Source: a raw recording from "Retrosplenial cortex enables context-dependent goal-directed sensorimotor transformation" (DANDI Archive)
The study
Thirsty head-fixed mice learn to lick for water within 1 s of a 3 ms deflection of one whisker, but only under one of two background noises, which alternate every 20 trials. Licking after a 10 ms tone is always rewarded. The study asks how context changes the flow of cortical activity from sensation to movement.

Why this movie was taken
It is one of many sessions, not chosen for what it shows. Awake mouse PB189, left dorsal cortex through cleared skull, widefield; single cells are not resolved. jRGECO1a (line inferred): brighter means more population calcium, but blood volume also alters brightness. One dF/F panel, black -4.8% to white +10.1%, relative to each pixel's 25th percentile; no haemodynamic, motion or bleaching correction. Anterior right, lateral up, midline at bottom; top right is outside the brain and can flicker. Each frame averages 15 raw frames at 100 Hz (0.15 s), so fast sequences blur; 0-29.85 s. Pixels 27.8 µm; picture enlarged 2x. Brown noise (whisker not rewarded): whisker deflection 2.9 s, first lick ~3.4 s, no water; no-stimulus trials 11.4 and 20.0 s, no lick response. Other movements are not listed. Approximate positions (x, y %): whisker S1 (36,42), whisker S2 (34,26), auditory (26,18), tongue/jaw S1 (61,41), tongue/jaw M1 (74,52), anterolateral motor (80,66), whisker M1/M2 (70,81), retrosplenial (43,90).

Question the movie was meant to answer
Does cortical signal change around the whisker deflection, licking or no-stimulus trials in the unrewarded context, and if so where and when?

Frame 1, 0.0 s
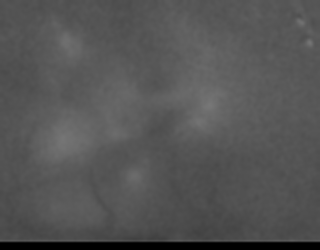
The dorsal cortex of this awake mouse is resting between trials, with weak, patchy activity 2.9 s before the whisker deflection. jRGECO1a in its neurons brightens when calcium enters during spiking, so each pixel pools many cells and their processes, mostly in upper layers; blood volume adds a slower change of its own.

In work on other mice, a whisker deflection travels through brainstem and thalamus to whisker S1, reaches S2 within tens of milliseconds and then whisker motor cortex. Licking engages the tongue and jaw areas and anterolateral motor cortex. Here brown noise signals that the whisker earns no water, yet the mouse will lick about 0.5 s after the deflection, so the test is where sensory and lick-related activity appear despite that context.

Most of the cortex now sits close to its own low baseline. Modest patches, roughly 1-2% above it, lie near auditory cortex, in tongue/jaw S1, in posterior cortex that is probably visual, and in a small medial spot that may be trunk or limb cortex. Whisker S1 is only faintly raised, and frontal motor areas are quiet. The patches probably reflect spontaneous activity, perhaps with ongoing noise or small movements, but one frame cannot separate these from blood volume.

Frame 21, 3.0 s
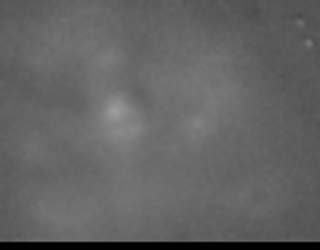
The whisker deflection at 2.9 s has evoked a focal response in whisker S1, which now stands about 4% above baseline as the brightest spot in the cortex, with a weaker spot of about 2% near whisker S2. The match to the whisker areas and onset within about 0.1-0.25 s fit thalamic input driving S1 neurons and their partners in S2. Blood volume changes too slowly to explain so abrupt a focal rise, 3.7% in one 0.15 s step. The unrewarded context therefore does not abolish the early sensory response, though one trial cannot show whether it is reduced.

Before the stimulus, patches of 1-3% came and went over the tongue/jaw, posterior and auditory areas and the cortex between whisker S1 and tongue/jaw S1, including a broad rise across tongue/jaw S1 and M1 at 2.0 s that had faded by 2.5 s. The new whisker S1 response exceeds these by only about 1%, so its timing and place identify it better than its size. Much of the dorsal cortex has also brightened slightly, with faint signal near whisker motor cortex, possibly early spread, arousal or movement. Anterolateral motor cortex shows no distinct focus yet, before the first lick at about 3.4 s.

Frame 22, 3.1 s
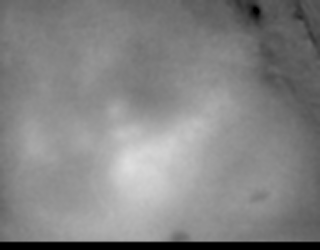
Within one 0.15 s step, activity has moved from a whisker-centred response to a broad cortical one, strongest in areas outside the whisker map. The new peak, roughly 8% above baseline, lies medial to whisker S1, probably in limb and trunk sensorimotor cortex. A band runs from it anterolaterally to tongue/jaw S1. Retrosplenial and posterior, probably visual, cortex gain about 3-4% in the same step, while most other cortex gains about 2%.

Whisker S1 gains only about 1%, less than the general rise, and is no longer the dominant focus; the S2 spot has blended into its surroundings. This pattern probably reflects the mouse starting to move its body and face, combining motor commands, sensory feedback and arousal. Sharp dark marks appearing near whisker motor cortex and the edges suggest brain movement, so part of the change may be artefact.

The first lick is still about to come. Tongue/jaw S1 is already engaged, but anterolateral motor cortex shares only the general rise, so specific lick preparation there is not evident.

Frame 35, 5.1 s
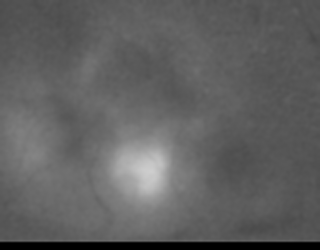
The cortex passes through a movement-like bout around the first lick, then most of it shuts down. By 3.3 s, in the 0.15 s that leads into the lick, the probable limb/trunk area already reaches the top of the scale, around 10%, and posterior, probably visual, cortex joins it at about 8%. Much of this activity therefore builds before or at lick onset and cannot all be lick feedback. By 3.8-3.9 s both dim to about 6% while lateral tongue/jaw S1 becomes the brightest area at about 8%, fitting feedback from licking, though later licks are not listed. The limb/trunk and posterior areas peak again at 4.2-4.4 s, suggesting a second burst of body movement or arousal; motion artefact is also strong then.

From 4.5 s the signal retreats. By 5.1 s whisker S1, tongue/jaw and frontal motor areas are near baseline and posterior cortex is only 2% above, but the limb/trunk focus remains near 7%, probably from continued movement or sensory input. Anterolateral motor cortex rose broadly, at most about 1% above the rest of the cortex, without its own focus. A vessel beside the limb/trunk focus turns dark late, so increased blood volume or displacement may contribute to the decline.

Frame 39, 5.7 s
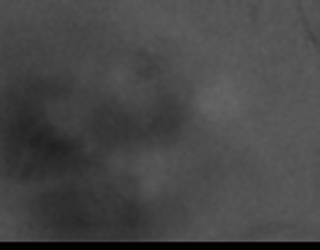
The limb/trunk cortex has now stopped the activity that outlasted the bout. Its focus falls from about 7% to near baseline, losing most of that by 5.4 s, which suggests its neurons largely ceased extra firing and jRGECO1a released its calcium, probably as body movement ended.

Posterior cortex, probably visual, then goes past rest to roughly 2-3% below baseline. Around 5.7 s a medial zone near retrosplenial cortex and the strip between whisker S1 and limb/trunk cortex also turn dark. Areas that were strongly active earlier undershoot, while frontal motor cortex stays near baseline and tongue/jaw cortex is about 1% above. Blood volume rising after the bout would absorb more light and fits this delay of 1-2 s. However, the medial drop of about 2% within 0.15 s looks fast for blood alone, so a synchronous lull in spiking probably adds to it. Without haemodynamic correction, the undershoot cannot be read as inhibition.

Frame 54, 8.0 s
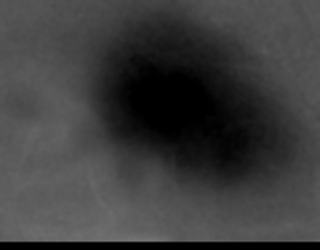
The mouse's cortex moves from a posterior lull into a deeper, coordinated drop across its face sensorimotor and frontal motor network, with no listed stimulus. Posterior, probably visual, cortex sinks to about 4% below baseline by 6.5 s and recovers by 7.1 s. As it recovers, the core between whisker S1 and tongue/jaw S1 falls to the display floor (-4.8% or lower), tongue/jaw S1 to about 4% below, and a second focus appears in frontal motor cortex just medial to tongue/jaw M1, beside anterolateral motor cortex. The drop wavers, is shallowest at 7.7 s, then deepens and spreads by 8.0 s, when tongue/jaw S1 also reaches the floor, tongue/jaw M1 about 4% below, whisker S1 nearly 4% below and anterolateral motor cortex about 3% below. Posterior and retrosplenial cortex stay near or slightly above baseline.

The paired face S1 and frontal motor drop and its rapid changes suggest that connected neurons reduce firing together, probably during orofacial stillness. This weakens the blood-after-activity account: the deepest zone is not the limb/trunk area that was most active. Medial vessels brighten, which may mean constriction or displacement, but added blood over the dark zone remains possible.

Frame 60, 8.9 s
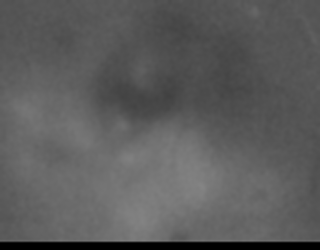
The mouth and face sensorimotor network leaves its lull, mostly within 0.9 s and without a listed stimulus, so this looks like a spontaneous or movement-linked change of state. Tongue/jaw M1 recovers first, already clearly lifted by 8.1 s. The core between whisker S1 and tongue/jaw S1 lingers near the display floor until 8.4 s, then rises quickly to about 1% below baseline. The two regions share the drop but are not locked together in recovery, which qualifies the earlier picture of one paired network.

M1's gain within a single 0.15 s step is too fast for blood clearing alone, so its neurons probably resumed firing and calcium refilled jRGECO1a; slower vascular recovery may add to the rest.

From 8.6 s, probable limb/trunk and medial cortex brighten, reaching roughly 2-3% above baseline by 8.9 s, with posterior cortex weaker. Anterolateral motor cortex shows no focus. This may mark renewed body movement or arousal, but movements are not listed.

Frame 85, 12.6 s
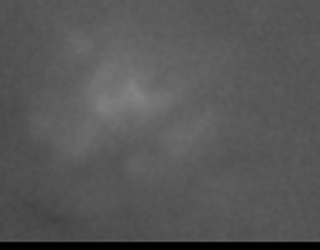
The cortex drops into a second lull confined to posterior, probably visual, cortex, then returns to scattered spontaneous activity. Posterior signal falls from about 2% above baseline at 8.9 s to 3% below by 9.4 s, most of it in one 0.15 s step, while tongue/jaw S1 rises to about 3% and the limb/trunk patch disappears. The lull deepens slightly and gains a small posteromedial focus near retrosplenial cortex by 10.1 s, then gives way to mild activity by 10.8 s. Such quick swings, with no strong posterior activity just before, favour neurons pausing and resuming together over delayed blood inflow, though blood may contribute.

Patches of about 2-4% then shift between whisker S1 and tongue/jaw S1. At the 11.4 s no-stimulus trial they are already present, at about 2%. Tongue/jaw S1 later strengthens to about 4% at 12.1 s, but this lies close to its other spontaneous rises and there is no anterolateral motor focus, so it is not clearly time-locked and fits the absence of a lick. Whisker S1 later reaches nearly 3% without a deflection, perhaps from whisking, so the evoked response of about 4% only modestly exceeds its spontaneous range; its timing is the stronger evidence.

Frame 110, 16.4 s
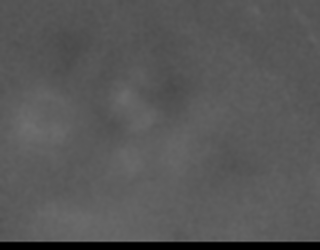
The cortex passes through two modest, apparently spontaneous episodes with no listed stimulus. After the whisker S1 activity fades at 13.2 s, tongue/jaw S1 rises first, to about 3% by 13.5 s. Probable limb/trunk cortex follows 0.3 s later, reaching about 3-4% by 13.8-14.0 s, perhaps as a small face movement is followed by a body movement. Limb/trunk cortex is quieter again, near 1%, by 14.4 s, but the face network stays engaged. By 15.2 s, a focus at the anteromedial edge of whisker S1 and a broader one between tongue/jaw S1 and M1 reach about 3%. At 15.8 s activity is strongest in lateral tongue/jaw S1, reaches weakly into M1, and joins brief posterior and auditory spots.

By 16.4 s these foci have largely faded, and auditory cortex and the cortex just behind tongue/jaw S1 are only slightly below baseline.

Probably jaw, whisker or body movement drives these shifts. Limb/trunk and mouth areas can thus activate separately, well below the bout's 10%. Anterolateral motor cortex shares the frontal rise without its own focus, so tongue/jaw activity alone is not evidence of a lick.

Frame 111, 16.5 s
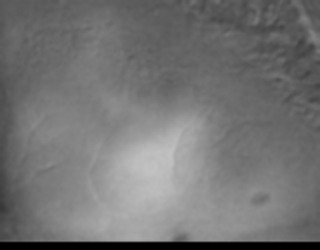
The mouse's limb/trunk cortex abruptly activates with no listed stimulus, most likely because the animal has started to move its body. Within one 0.15 s step, this area medial to whisker S1 rises from about 0.5% to 6% above baseline, and a narrower arm of activity reaches anterolaterally to the edge of tongue/jaw S1. Most other cortex gains about 1-3%, with more along the midline and near whisker motor cortex.

Neurons firing together, through motor commands, limb feedback and arousal, can produce so fast a focal rise; blood volume is too slow. Vessel edges turn sharply light and dark at the same moment, which indicates brain movement and fits a body movement, though displacement or defocus may add to the general brightening.

The layout closely resembles that at 3.1 s, just after the deflection. This supports reading that broad phase as movement-related rather than whisker-specific. Whisker S1 and anterolateral motor cortex again share only the general rise.

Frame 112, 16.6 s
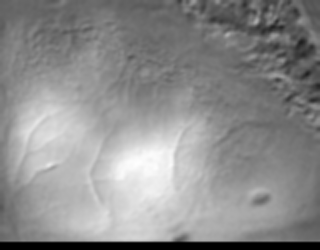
The presumed body-movement episode now recruits posterior, probably visual, cortex, while limb/trunk cortex keeps climbing. Within 0.15 s the limb/trunk focus goes from about 6% to 9-10% above baseline, close to the display ceiling, and a separate posterior focus jumps from about 3% to 8%. Retrosplenial and other medial cortex gain roughly 2-3%, whereas whisker S1, auditory and anterolateral motor cortex change much less.

The posterior step lags the limb/trunk onset by about one frame. Around the first lick the lag was less clear: posterior cortex already gained about 3% in the same step as the limb/trunk onset, then caught up in the next. That the pair recurs without a listed stimulus or lick suggests a shared movement and arousal sequence. In other mice, primary visual cortex depolarizes at running onset and then hyperpolarizes, while a neighbouring visual area only hyperpolarizes (PMC5883328), so a rise here is plausible but not universal; shifting visual input could also contribute.

Vessel edges are sharper still, so the brain is displaced further. Displacement may inflate the values, but the broad foci between vessels are hard to explain by it alone.

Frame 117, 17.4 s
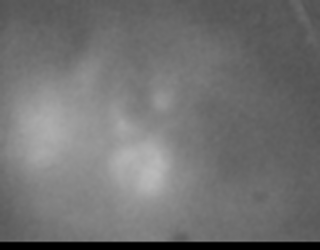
The presumed body-movement episode peaks and then winds down, with frontal cortex and the arm toward tongue/jaw S1 disengaging further than the limb/trunk and posterior areas. Limb/trunk cortex reaches the display ceiling, about 10%, at 16.8 s. Vessel edges have largely smoothed out by then, yet both main foci remain strong, so displacement does not explain them and neuronal activity is the better reading.

The decline is uneven. By 17.1 s posterior, probably visual, cortex has eased from above 8% to about 6% while limb/trunk cortex still holds 8-9%; posterior cortex then reaches about 5%, and the arm toward tongue/jaw S1 fades mainly after that. By 17.4 s limb/trunk cortex remains near 6%, resolved into two adjoining lobes that may be different body-part maps, and frontal motor areas are near 1-2%. This probably reflects falling spiking plus jRGECO1a's slower calcium release, with residual movement or sensory feedback sustaining the foci.

Small spots of roughly 3-4% emerge at the medial edge of whisker S1 and between it and tongue/jaw S1, perhaps from whisking or facial movement.

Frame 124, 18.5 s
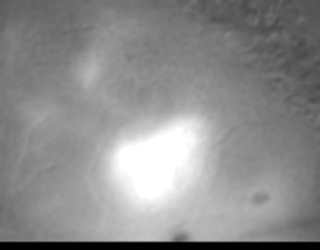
The mouse's limb/trunk cortex reactivates in two surges, the second being its broadest and strongest activation so far, so the decline at 17.4 s was only a pause. At 17.6 s limb/trunk and posterior cortex rise together to roughly 8%, then both fall by 18.0 s. Limb/trunk cortex then jumps to about 9% by 18.1 s and exceeds the display ceiling (10.1%) by 18.5 s, spreading anterolaterally to the medial edge of tongue/jaw S1.

Posterior, probably visual, cortex instead drops to about 3% by 18.1 s and regains less than 1%, no more than the cortex as a whole. The two areas can thus start in the same frame or separate altogether, so posterior recruitment is not a fixed, delayed part of the movement sequence. Vessel edges sharpen with both surges, fitting renewed body movement, but these diverging changes argue against displacement alone. Probably a different or more forceful movement recruits more limb and trunk neurons through motor commands and feedback.

A narrow focus between auditory cortex and whisker S2 reaches about 5-6%, cause unclear. Frontal cortex shares a milder rise, without an anterolateral motor focus. All this precedes the 20.0 s no-stimulus trial.

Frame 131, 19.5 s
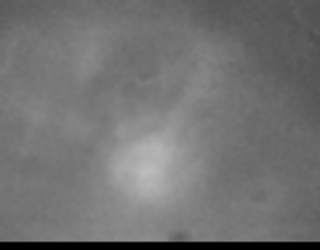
The mouse's limb/trunk cortex winds down from its strongest surge, and its parts disengage separately, as expected if neighbouring body-part maps follow different phases of a movement. The anterolateral part eases at 18.6 s and strengthens again at 18.8 s, and by 18.9 s it holds the peak while the posterior and medial parts fade. The balance then shifts gradually. From 19.1 to 19.4 s the posteromedial lobe recovers from about 5% to 7% while the anterolateral arm keeps falling, from 7-8% to about 6%; the brightest point, about 8%, still lies between them. By 19.5 s the posteromedial lobe alone is the peak, near 6%. Probably these are forelimb and hindlimb or trunk territories, but the movements are not listed.

Vessel edges have smoothed by 18.8 s while the core is still saturated, so neuronal activity is again the better reading. Falling spiking and calcium release from jRGECO1a probably set the decline, perhaps with added blood.

The focus between auditory cortex and whisker S2 fades by 18.9 s, broadly with the surge, suggesting a shared movement-related drive. A faint band, about 3%, now reaches lateral tongue/jaw S1. Frontal motor areas return to 1-2%, so the 20.0 s no-stimulus trial will begin on residual body-related activity.

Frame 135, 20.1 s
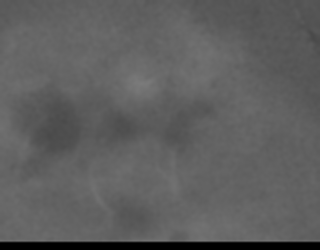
The mouse's limb/trunk cortex ends its bout, and the surrounding cortex quiets in steps. Limb/trunk signal falls from about 6% to 4% by 19.6 s and roughly 1% by 20.1 s, probably as body movement stops, firing subsides and jRGECO1a releases calcium. The cortex between it and tongue/jaw S1 dims to near baseline by 19.8 s, while lateral tongue/jaw S1 holds about 3% before fading. Posterior, probably visual, cortex still shows about 3% at 19.8 s, then drops to slightly below baseline by 20.1 s, too fast for blood volume alone.

The posterior, retrosplenial and whisker S1–limb/trunk border lows recall those at 5.7 s, suggesting a recurring post-movement lull; blood may add, and pale vessel edges may reflect constriction or displacement.

The 20.0 s no-stimulus trial falls within this decline, with no anterolateral motor focus, consistent with no lick. A weak 2% spot at the anterolateral edge of whisker S1 is within its spontaneous range.

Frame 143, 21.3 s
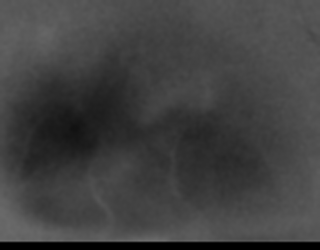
The mouse's cortex rebounds briefly, then falls into a deeper, wider lull with two centres. By 20.6 s the posterior low has reversed: the far posterior, probably visual, margin reaches about 4% above baseline, and a band lateral to tongue/jaw S1 and M1 about 3%. This begins 0.4 s after the no-stimulus trial starts, but without an anterolateral motor focus, and one trial cannot link the two.

Posterior cortex falls again by 20.9 s, reaches about 2% below baseline at 21.0 s and largely recovers one frame later. A second low appears at the medial border of tongue/jaw S1 and M1 by 21.1 s, while a small limb/trunk strip stays faintly active. Both lows then deepen abruptly: posterior cortex reaches about 3-4% below baseline, extending into whisker S1, and frontal motor cortex from tongue/jaw M1 toward whisker M1/M2 about 2%.

Reversals this fast suggest populations resuming and pausing firing together, perhaps as the animal becomes still, over slower blood inflow. The rebound means the 20.1 s low was not the start of one continuous post-movement lull.

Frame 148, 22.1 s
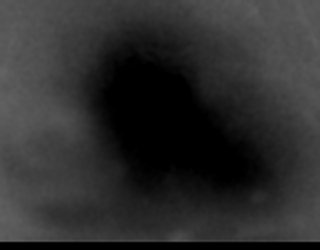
The mouse's sensorimotor cortex drops into the widest lull so far, while posterior, probably visual, cortex comes out of its own. At 21.5 s the cortex between whisker S1 and tongue/jaw S1 briefly rises to about baseline or just above. Within 0.15 s it reverses to roughly 3% below, and its core reaches the display floor (-4.8% or lower) by 21.8 s. The low then spreads anteromedially, so by 22.1 s whisker S1, much of limb/trunk cortex and tongue/jaw S1 are at or near the floor, with a lobe into frontal motor cortex that includes the anterolateral area. The floor now covers nearly three times the area it did at 8.0 s; the true depths cannot be compared below the floor.

Posterior cortex moves the other way, from about 4% below baseline to near it. This repeats the 6.5-8.0 s order, suggesting a recurring network state rather than chance. A brief rise before a collapse this fast suggests synchronized firing, then a shared pause, as in the large slow fluctuations of quiet waking in other work (PMC6476345); blood volume may deepen it. Because limb and whisker areas join, orofacial stillness alone is now too narrow an explanation.

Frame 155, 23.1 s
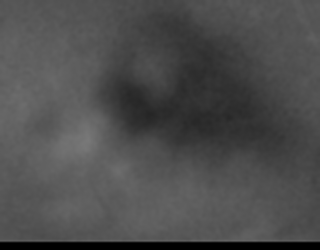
The mouse's sensorimotor cortex comes out of its widest lull from the medial side first, so the shared pause breaks up region by region. The low extends slightly further into limb/trunk cortex at 22.2 s, then that area rises from the display floor to roughly 2-3% below baseline in one 0.15 s step and is near baseline by 22.5 s. Such speed favours neurons resuming firing over blood clearing. With no strong overshoot or sharpened vessel edges, a large body movement is an unlikely trigger.

The frontal lobe lags, and the core between whisker S1 and tongue/jaw S1 remains lowest, at the floor until 22.7 s. As at 8.4 s, this core recovers late, possibly reflecting shared local circuitry or residual blood. Tongue/jaw S1 and M1 do not recover smoothly: they ease, sink again by about 1% at 22.7 s, ease at 22.8 s and dip once more at 22.9 s, as if firing resumes and stops repeatedly. By 23.1 s the core and tongue/jaw S1 are roughly 2% below baseline, with a lateral patch recovering sooner.

Posterior cortex behaves as smaller units: a brief focal low appears beside a spot about 2% above baseline, probably visual or association cortex.

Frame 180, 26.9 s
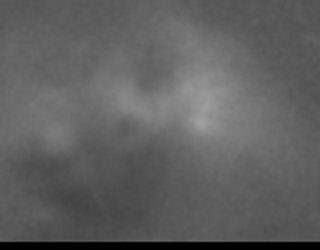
The mouse's face network leaves the long lull, flares and collapses once more, then returns to local spontaneous activity. Most areas near baseline by 23.3 s relapse at 23.4 s, when the core between whisker S1 and tongue/jaw S1 is about 3% below baseline, before tongue/jaw S1 rebounds to nearly 4% at 23.6 s. By 24.3 s the core, the last part to recover, is the strongest focus at about 4%, and activity moves into tongue/jaw S1 at nearly 5% by 24.5 s. It then collapses: parts of tongue/jaw S1 lose over 5% within 0.15 s, the steepest fall so far, and by 24.8 s core and tongue/jaw S1 are 3-4% below baseline, with a tail into frontal motor cortex. Most of this recovers by 24.9 s, too fast for blood volume. A burst followed by a shared pause fits.

Posterior, probably visual, cortex stays about 3% above baseline throughout this pause, so a posterior lull is not required before one.

A small frontal motor patch, between tongue/jaw M1 and whisker M1/M2, follows at nearly 3% at 25.1 s. Tongue/jaw S1 reaches nearly 5% at 25.5 s with spread into M1, quiets by 26.3 s, and reactivates at 26.9 s with an arm to whisker S1. Smooth vessel edges argue against large body movement. With no listed stimulus, these foci match or exceed the evoked whisker response, so amplitude alone cannot identify a sensory response. Anterolateral motor cortex shows no separate focus.

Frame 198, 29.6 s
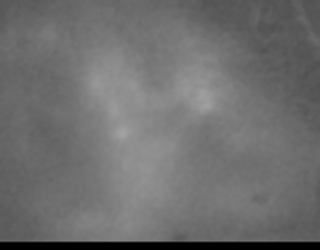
The mouse's posterior, probably visual, cortex falls into a brief local pause while its face cortex stays above baseline, so lulls need not be shared across networks. A posterior patch about 2% above baseline at 26.9 s gives way to a low by 27.2 s, together with a separate low of about 1.5% in retrosplenial cortex that is gone one frame later. The posterior low is centred farther posterolaterally by 27.8 s, at roughly 2-3% below baseline, and is gone by 28.1 s, with a small active spot beside it. Such quick, compact reversals favour neurons pausing and resuming together over blood inflow.

Tongue/jaw S1 remains raised but weakens to about 1-2% by 28 s. It then builds again and, by 28.8 s, forms several foci of 4-5% with the core beside whisker S1, perhaps reflecting facial movement. By 29.6 s activity broadens: a band runs from whisker S2 and posterior whisker S1 through limb/trunk cortex, now nearly 4%, toward the midline at about 3%. Slight vessel marks medially suggest brain movement, so a small body movement or arousal is plausible. There is no listed stimulus and no anterolateral motor focus.

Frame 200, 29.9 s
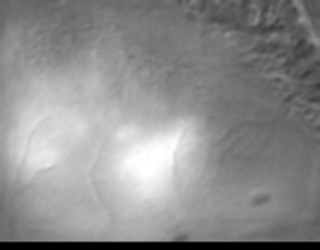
The mouse's limb/trunk cortex launches another abrupt bout, and posterior, probably visual, cortex follows one frame later. Limb/trunk signal climbs from nearly 4% at 29.6 s to 7-8% at 29.7 s and reaches the display ceiling by 29.9 s. Posterior cortex shows only a small spot at 29.7 s, then rises broadly to about 8%, with retrosplenial cortex near 5-6%. This order matches the bout at 16.5 s and, less sharply, the one near 3.1 s, where posterior cortex began to rise in the same frame, so a shared body-movement and arousal sequence is the likeliest reading. Sharp vessel edges show brain movement, which may inflate the values.

Tongue/jaw S1 slips from about 4% to 3% and stops standing out from the general rise as limb/trunk cortex ignites, and anterolateral motor cortex shows no focus, so orofacial drive is unlikely to lead.

For the question, the deflection evoked a brief whisker response, but the broader activity around the lick resembles these unprompted bouts. Neither no-stimulus trial gave a clear time-locked response. One trial cannot establish a context effect.

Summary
Sensory input, movement and internal state probably all drive calcium in this mouse's dorsal cortex, and jRGECO1a pools them. The cortex began quiet and patchy (0.0 s). The deflection at 2.9 s evoked a response of about 4% in whisker S1, with a weaker S2 spot (3.0 s). From 3.1 s, probable limb/trunk cortex led broad activation, reaching the display ceiling by 3.3 s as the lick approached, with posterior, probably visual, cortex and tongue/jaw S1, until about 4.5 s; limb/trunk cortex outlasted it to about 5.4 s.

Similar bouts arose without listed stimuli at 16.5-19.5 s and 29.7-29.9 s, probably with body movement, since vessel edges sharpened. Between bouts, face and whisker areas produced local spontaneous activity of 2-5%. Posterior cortex and the sensorimotor network also sank below baseline, most deeply at 7.1-8.4 s and 21.6-22.9 s, with a brief face-network collapse at 24.6-24.8 s that lost about 7% in 0.3 s and mostly recovered in one frame. The same central region in a calcium-insensitive control mouse, which did not lick, never stepped by more than about 1.5% per frame. The speed of these swings therefore suggests populations pausing and resuming together, although uncorrected blood volume probably contributes and the movie cannot separate the two.

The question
Partly. Signal clearly changes just after the deflection: whisker S1, and weakly S2, at 3.0 s, then a broad limb/trunk-centred activation from 3.1 s, before the lick at about 3.4 s. Tongue/jaw S1 joins and is brightest at 3.9 s, about 8%. Whisker M1/M2 shares only the general rise, and anterolateral motor cortex never forms its own focus. The broad phase resembles the unprompted bouts (16.6, 29.9 s), so it cannot be assigned to the whisker or lick. The no-stimulus trials (11.4, 20.0 s) show no clear time-locked response: after the first, tongue/jaw S1 rises to about 4% at 12.1 s, near its spontaneous range; the second falls within a declining bout and is followed by a posterior rebound at 20.6 s. Without rewarded-context trials, the movie cannot show a context effect.

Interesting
1. Limb/trunk cortex ignited about one frame before posterior cortex at 16.5 and 29.7 s. The order was less clear at 3.1 s and absent at 17.6 s, when they rose together, and at 18.1-18.5 s limb/trunk cortex surged largely alone. Body movement may recruit arousal or visual input variably. Confidence is low to moderate for the order and low for the cause. Motion-corrected 100 Hz data with body and pupil video, in light and darkness, would test it.

2. The two long sensorimotor lulls followed a posterior lull (6.5 to 8.0 s; 21.3 to 21.8 s), and the core between whisker and tongue/jaw S1 recovered late. The order is not fixed: the 24.8 s collapse came with posterior cortex about 3% above baseline, the posterior lull at 9.4-10.4 s had no sensorimotor lull after it, and in another session of this mouse the two overlapped. These may be local pauses of quiet wakefulness that only sometimes coincide. Confidence is low. Haemodynamic correction plus electrode recordings in both regions would separate silenced spiking from blood.

3. Neighbouring limb/trunk lobes alternated at 18.6-19.5 s, perhaps as forelimb and hindlimb or trunk maps followed different movement phases. Confidence is low. Tactile mapping of each body part with limb tracking would test it.

